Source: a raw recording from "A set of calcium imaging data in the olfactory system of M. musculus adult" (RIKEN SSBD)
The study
In vivo two-photon GCaMP imaging of the adult mouse olfactory system (sensory neuron cell bodies, their axon terminals in glomeruli, and mitral/tufted cells), comparing activity during nasal airflow and during odors at several dilutions.

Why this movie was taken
It is one trial of an odor series, here ethyl hexanoate 1:100 (dilution inferred from the file name), in a tracheotomized mouse with artificial sniffing, one cycle per 0.6 s (inferred). GCaMP3 reports calcium in mitral/tufted cells, inferred to be dendrites in glomeruli. Both panels show the same 509 x 509 µm field. Left: fluorescence in gray, fixed contrast. Right: dF/F against the mean of 48-53 s; black no change, red +30%, yellow +80%, white +150% or more, blue -25%, cyan -50%. The 88 frames are 0.429 s apart (3-frame running mean), from 39.9 to 77.3 s of an 81 s recording. Stimulus times are not recorded; odor onset at about 55 s is inferred from other trials of the series, offset unknown. No motion or bleaching correction; single sniffs are not resolved and flicker may be aliasing.

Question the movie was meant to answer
Does mitral/tufted cell calcium change around the odor presentation and, if so, where, when and in which direction?

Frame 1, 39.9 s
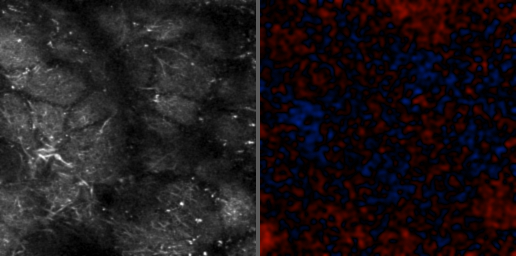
Mitral and tufted cells, the output neurons of the olfactory bulb, fill this field with their apical dendrites. Each cell normally sends one primary dendrite into a single glomerulus, where its tuft receives glutamate from sensory axons that share one odorant receptor. Here the GCaMP3-labelled tufts probably form the rounded, finely textured domains, roughly 100 µm across and separated by darker borders, while thicker dendrites run through and between them as bright strands. The dark band between the two groups of glomeruli may be the shadow of a surface blood vessel.

In other work, periglomerular and short axon cells inhibit these tufts, and airflow alone can drive them because sensory neurons also respond to mechanical force. Ethyl hexanoate could therefore raise calcium in glomeruli whose receptors bind it and lower it in others through inhibition, or by suppressing airflow-driven input.

Now, before the inferred odor onset, the tufts appear to be at their resting level under artificial sniffing. Most differences from the 48–53 s reference are weak and finely mixed in sign. A few broader patches, slightly lower over a left-hand glomerulus and slightly higher near some edges, may be slow baseline fluctuation, sniff-phase aliasing or tissue drift. No glomerulus stands out as strongly activated.

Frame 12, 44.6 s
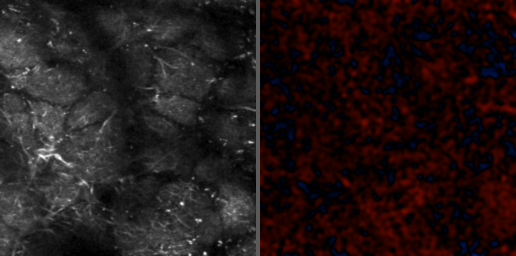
The mitral and tufted cells stay at rest, with no sustained calcium response in any glomerulus. The lower calcium signal noted over a left-hand glomerulus was back near reference within about 3 s, so it was a passing fluctuation rather than lasting inhibition. Other glomerulus-sized patches also rise or dip weakly and are gone or moved a second or so later. Some may be real: in other work, tufts show spontaneous and sniff-driven calcium activity, and sister dendrites in one glomerulus tend to rise and fall together. Sniff aliasing could produce similar patches.

By 44.6 s the signal is slightly raised across almost the whole field, including the dark band between glomerular groups. A rise that ignores glomerular borders fits diffuse out-of-focus neuropil signal or a small focus shift better than input through particular receptors. One thin process at the right-hand edge is now more continuous and brighter, which could be a dendritic calcium rise or the same focus shift.

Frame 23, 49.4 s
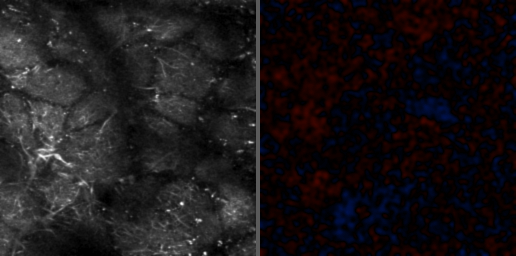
The mitral and tufted cells are still without an odor-like response, but individual glomeruli fluctuate within their own borders. In the lower-left group, tuft calcium in one glomerulus rises about 7% at 45.5–45.9 s while its neighbour dips by about 4%; both are back near reference by about 47 s. In the small oval glomerulus of the right-hand group, tuft calcium is raised by about 4% at 46.8 s and dips by a similar amount at 48.9–49.4 s, while its larger neighbour changes much less. Because such changes fit glomerular outlines, they are probably shared among sister tufts, through varying sensory input or local inhibition. Sniff aliasing could still shape their timing, and a weak dip does not show lasting inhibition.

The field-wide rise at 44.6 s was largely gone by 46.3 s, lingering mainly along one edge, which favours a brief focus or tissue shift over receptor-specific input. The right-hand process also faded back to reference by about 49 s, so there is no lasting dendritic response there. The quiet since 48 s is partly built in, because these frames contribute to the reference.

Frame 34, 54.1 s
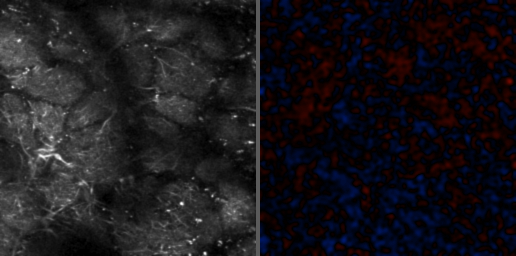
The mitral and tufted cells remain without a sustained response just before the inferred odor onset, but individual glomeruli keep fluctuating separately. In the small oval glomerulus of the right-hand group, tuft calcium recovers from its dip by 50.2 s and is weakly raised at 51.1 s, so the dip was not lasting inhibition. In the left-hand group, the large glomerulus bordering the dark band then rises at 51.9–52.4 s while a neighbour below it dips; both are close to reference by 53.2 s.

Opposite changes in adjacent glomeruli are hard to explain by a uniform focus shift. They fit separate sensory input to each glomerulus, perhaps airflow-driven, with sister tufts changing together. Inhibition between glomeruli is possible, but one brief pairing cannot show it, and sniff aliasing could still set the timing.

At 54.1 s, now outside the reference window, only weak mixed differences remain, giving a usable baseline: an odor response must be stronger or longer than these roughly one-second fluctuations.

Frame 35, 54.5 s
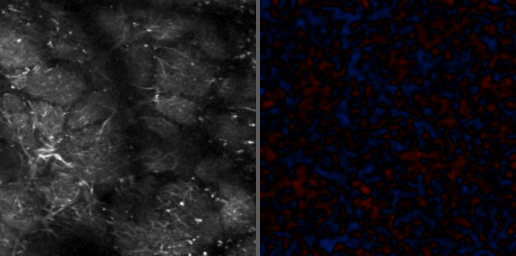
The mitral and tufted cells are still at rest at 54.5 s, with no calcium change that stands out from the fluctuations of the past 15 s. Weak rises and dips remain finely mixed across the glomeruli. The shallow dip in the lower part of the field at 54.1 s has broken up, so it was not the start of inhibition. Tufts in a lower left-hand glomerulus and in a dim glomerulus across the dark band are marginally raised, but these patches are small, do not fill either glomerulus and are no stronger than earlier flicker.

If odor onset is near 55 s, this is what the circuit should show: ethyl hexanoate has yet to reach the sensory neurons and drive their glutamate release onto the tufts. A real response would probably grow over the next few frames and fill particular glomeruli; the three-frame averaging would soften its first rise.

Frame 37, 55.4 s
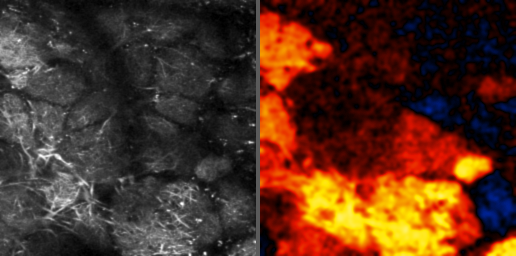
The mitral and tufted cells now respond strongly, and the response follows glomerular borders, as expected if ethyl hexanoate has reached sensory neurons whose receptors bind it. At 54.9 s, tuft calcium is up about 15–30% across the lower glomeruli and in a small, previously dim glomerulus on their right. By 55.4 s it is up roughly 60–85% there, dendritic strands brighten, and glomeruli along the left edge and across the dark band have joined. Probably, glutamate from sensory axons depolarizes sister tufts together, opening calcium channels and NMDA receptors. The lower glomeruli's apparent lead may only reflect line-by-line scanning.

Other glomeruli barely change, and a lower-right one beside strongly excited tufts falls by about 8%, a dip that recurs in two repeat trials and is therefore probably linked to the odor. The small oval one dips about 5%, no more than its earlier fluctuations. A fall with sharp glomerular borders beside rising tufts argues against a focus shift. Inhibition by periglomerular or short axon cells, or loss of airflow-driven input, could explain it, but whether it lasts is not yet clear.

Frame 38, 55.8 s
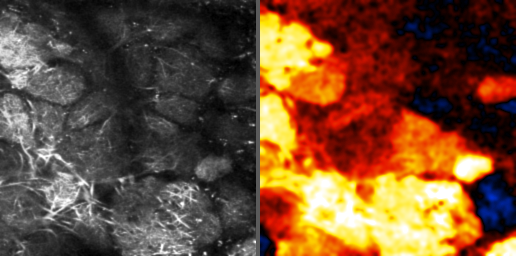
The odor response is still growing and is recruiting glomeruli in sequence. Tufts already active at 55.4 s climb further, with calcium now up about 100–150% in the lower glomeruli, along the left edge and in the small, previously dim glomerulus. The large oval glomerulus below the upper-left group, near reference one frame ago, is now up about 50–60% right to its border, so its sister tufts probably receive a shared, later input. Its delay, roughly one sniff, could reflect receptors that bind ethyl hexanoate more weakly, or slower local excitation after early inhibition; this movie cannot separate these.

A neighbouring elongated glomerulus rises only to about 25%, and the faint rise around it and in the dark band is probably partly out-of-focus light from active dendrites. The lower-right glomerulus stays about 9% below reference beside strongly excited tufts, consistent with continuing inhibition or lost airflow drive. The small oval glomerulus is back within about 1% of reference, so no lasting suppression shows there.

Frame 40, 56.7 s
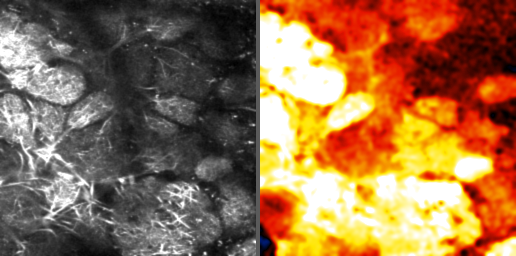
The excitation now spreads into glomeruli that were silent or suppressed at first. Calcium in the late-starting large oval glomerulus climbs from about 50–60% to about 150%, the top of the display range, and its elongated neighbour follows, from a weak rise to roughly 120–150%. Both fill to their borders, which supports shared input to sister tufts over stray light.

The suppressed lower-right glomerulus reverses: it is about 15% above reference by 56.2 s and up nearly 50% at 56.7 s, so its suppression lasted only about a second. The small oval one jumps to roughly 55%. Probably early-active glomeruli recruited inhibition through local interneurons, and slower or weaker sensory input then overcame it as odor built up over successive sniffs.

The response is still selective despite the high concentration: the large upper right-hand glomerulus is up only about 10%, and a lower-left one about 30%. Whether they are weakly tuned or only slow cannot yet be told. The diffuse rise in the dark band is probably mostly out-of-focus light.

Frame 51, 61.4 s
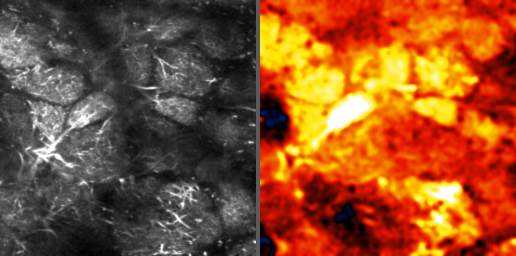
The odor response changes hands: several of the earliest glomeruli shut down while late ones take over. Tuft calcium in the left-edge glomerulus falls from above 150% to about 15% by 58.4 s and reaches rest by about 60 s, with part of it about 5% below at 61.4 s. The lower-left glomeruli and the small, previously dim one also collapse, to about 5–15% and 25%. Early onset does not always bring early shutdown: the upper-left tufts and the lower-right branching dendrites, just as early, decline slowly and are still up about 80–90%.

Meanwhile, the small oval glomerulus peaks around 58 s and declines slowly, while the elongated glomerulus stays near 150% or above and its dendrite remains raised. The large upper right-hand glomerulus, nearly silent at first, rises to about 80% by 59.7 s with its neighbour: it was late.

Shutdown beside sustained activity argues against simple odor removal or bleaching. Sensory neurons with high-affinity receptors may enter depolarization block; in other mice the most sensitive glomerulus adapts rapidly at high concentration, already in its sensory terminals, and drops below baseline (PMC11633753). Interneuron inhibition, acting on sensory terminals or tufts, could contribute. Weaker-driven glomeruli, perhaps released from inhibition, keep firing.

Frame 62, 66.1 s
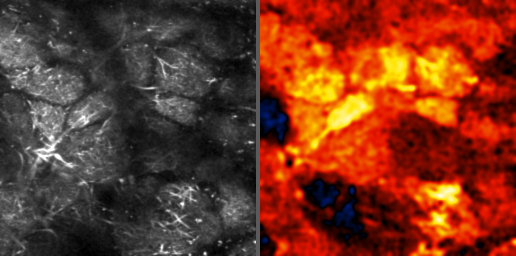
The mitral and tufted cells are relaxing slowly, with late glomeruli still active and several early ones back at rest or slightly below. Tuft calcium in the elongated glomerulus slides from near 150% to roughly 90–100%, the upper-left glomeruli fade to about 40–50%, and the small oval one falls to about 55%. The large upper right-hand glomerulus and its neighbour hold better, losing about a fifth, while the branching dendrites of the lower-right glomerulus lose about a quarter to a third. The broad dim domain below the small oval drops from about 33% to 14%, faster after 64.4 s.

In other work GCaMP3 decays within about a second, so this five-second decline probably reflects fading drive, through adaptation or slow odor clearance. No shared sharp drop marks odor offset.

The left-edge dip widens to most of that glomerulus, at about 5% below reference, and from about 63 s patches of the lower-left tufts sink by a similar amount. The left-edge dip recurs in two repeat trials, whereas that lower-left glomerulus stays slightly raised in them, so only the first looks dependable. Loss of spontaneous sensory firing during depolarization block, lasting inhibition or lost airflow-driven input could each explain it; bleaching alone would not pick out single glomeruli.

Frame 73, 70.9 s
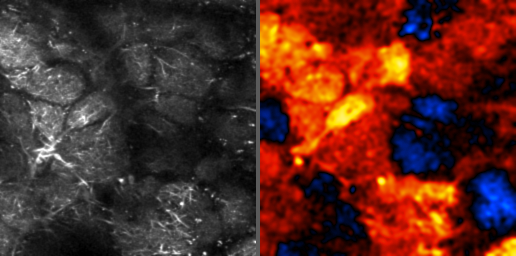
Many glomeruli now change together within about a second, probably because the odor has ended. At 67.0–67.4 s, tuft calcium jumps briefly in the small oval glomerulus, from about 50% to 70%, in the tufts beside the elongated glomerulus and in one near the right edge, while the far upper-left tufts start to fall from about 40% to 20%. The right-hand glomeruli then lose their excitation. The large upper right-hand one falls from about 65% to 35% by 69.1 s and 20% by 70.9 s; the small oval one is near 10% by 69.1 s and about 10% below rest by 70.4 s. The broad dim domain sinks about 5% below, and the glomerulus at the lower-right edge nearly 20%. The same sequence in two repeat trials fits a stimulus-locked event.

The brief rise could be relief from adaptation or inhibition as concentration falls, or a pressure change acting on mechanosensitive sensory neurons. The undershoot could be inhibition outlasting excitation or reduced airflow-driven input; bleaching is too gradual.

Persistent activity elsewhere complicates a simple offset: the elongated glomerulus stays near 75–90%, and the far upper-left tufts climb again to about 55%. Lingering odor at sensitive receptors or recovery from adaptation or inhibition could sustain them.

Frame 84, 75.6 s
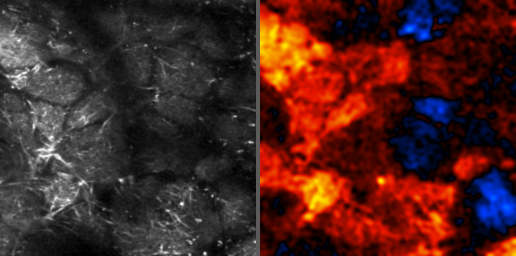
The lower-left tufts that had fallen to rest reactivate, while the late glomeruli relax. In one glomerulus there, calcium is at reference at 70.9 s, rises within its borders from about 71.7 s and averages about 60% by 75.6 s. The small, dim glomerulus beside the suppressed lower-right one, another early responder, returns from about 10% to 20–25%. The left-edge glomerulus, which shut down fastest, climbs from its dip to about 5% above reference.

Meanwhile, the elongated glomerulus falls from about 75% to 35%. A late rise in early responders fits odor washing out: as concentration drops, sensitive sensory neurons could leave depolarization block and fire again on residual odor. Rebound after strong stimuli has been described in other work and attributed to recovery of sodium channels (PMC11633753). This strengthens that explanation for the early shutdown, but lifted presynaptic or tuft inhibition could do the same. The roughly four-second climb looks slow for a simple rebound burst.

The small oval and lower-right-edge glomeruli stay about 10% and 20% below rest, so suppression there outlasts the odor-driven peak.

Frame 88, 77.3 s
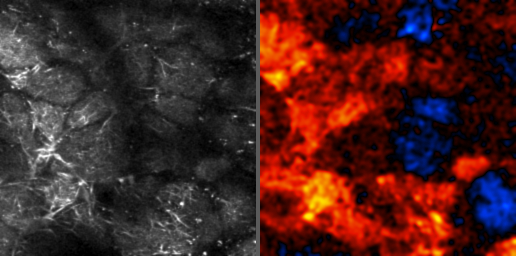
The circuit is still winding down unevenly when the movie ends, more than 20 s after the response began. The reactivated lower-left tufts level off near 60–65% and ease only slightly by 77.3 s, a neighbouring part of that group climbs to about 30%, and the small dim glomerulus rises to about 30%. The left-edge glomerulus, the first to shut down, rises to about 15% above rest before easing. Responses that grow or last for seconds suggest continuing input, perhaps residual odor at sensitive receptors, rather than a brief rebound burst. The far upper-left tufts fall from about 60% to 40%, and the large oval glomerulus from about 30% to 20%, so drive is fading there.

The small oval glomerulus and a patch at the upper edge stay about 10% below rest, the broad domain about 5%, and the lower-right-edge glomerulus about 17%. Suppression this long outlasts a typical afterhyperpolarization; lasting inhibition or reduced airflow-driven input fits better. Several right-hand glomeruli sit exactly at rest, so bleaching adds little. Ethyl hexanoate therefore probably evoked both rises and falls, with each glomerulus following its own time course, but this trial cannot identify the mechanism.

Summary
Mitral and tufted cells send dendritic tufts into glomeruli, where sensory axons sharing one odorant receptor excite them and local interneurons can inhibit them. From 39.9 to 54.5 s, tuft calcium showed only weak fluctuations of a few percent. At about 54.9 s the lower glomeruli began to respond; by 55.8 s they, the left-edge glomeruli and a small, dim one were up about 100–150%, while a lower-right one fell about 9%. By 56.7 s that one had reversed and slower ones had joined. From about 58 s several early responders collapsed to rest or just below, although others as early declined slowly, while late glomeruli stayed active and faded until about 67 s. Then many glomeruli changed together, some rising briefly before they fell, probably at odor offset, and several right-hand ones sank about 5–20% below rest. Early-responding lower-left tufts reactivated from about 71.7 s and were still raised at 77.3 s. Adaptation or depolarization block of sensory neurons, inhibition and odor washout are plausible causes, but none was measured.

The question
Yes: tuft calcium changes in both directions and glomerulus by glomerulus, with rises of 100% or more and falls of up to about 20%. Where and in which direction are clear for this trial; when is only partly answered. The frame at 54.1 s shows the quiet baseline. At 55.8 s many glomeruli are excited and the lower-right-edge one is weakly suppressed. At 66.1 s late glomeruli dominate while the early left-edge one lies about 5% below rest. At 77.3 s reactivated tufts coexist with suppressed right-hand glomeruli. Two repeat trials of the same field show nearly the same sequence at the same times, so the main changes are locked to the stimulus. Stimulus times are not recorded, so latency and offset responses cannot be measured, and some changes outlast the movie. Without a blank, odor and airflow or valve effects cannot be separated. Bleaching looks small.

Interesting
1. The final activity map partly resembles the first: lower-left tufts and the small dim glomerulus are raised while the lower-right-edge one is suppressed (55.8 and 77.3 s). Sensitive receptors may respond at low concentration as odor rises and falls, and be blocked between, as shown elsewhere for a most-sensitive glomerulus (PMC11633753). The pattern is clear, the cause moderately likely. Test: dilution series with a photoionization detector and sensory-axon imaging.

2. The lower-right-edge glomerulus goes from weak suppression to excitation to stronger suppression, in this trial and both repeats. The small oval one shows the later two steps clearly, but its first dip is no larger than its baseline fluctuations. Inhibition may dominate when a glomerulus's own input is weak. The sequence is clear, the cause uncertain. Test: block GABA receptors, and repeat the odor without nasal airflow to check for lost airflow drive.

3. Near the lower-right glomerulus, branching dendrites stay active at 66.1 s while tufts beside them are only weakly raised. Sister cells may differ, perhaps mitral versus tufted, but the spaces between these dendrites are raised too, so they could simply belong to a separate glomerulus. My confidence is low. Test: sparse labelling with depth stacks and simultaneous soma imaging.

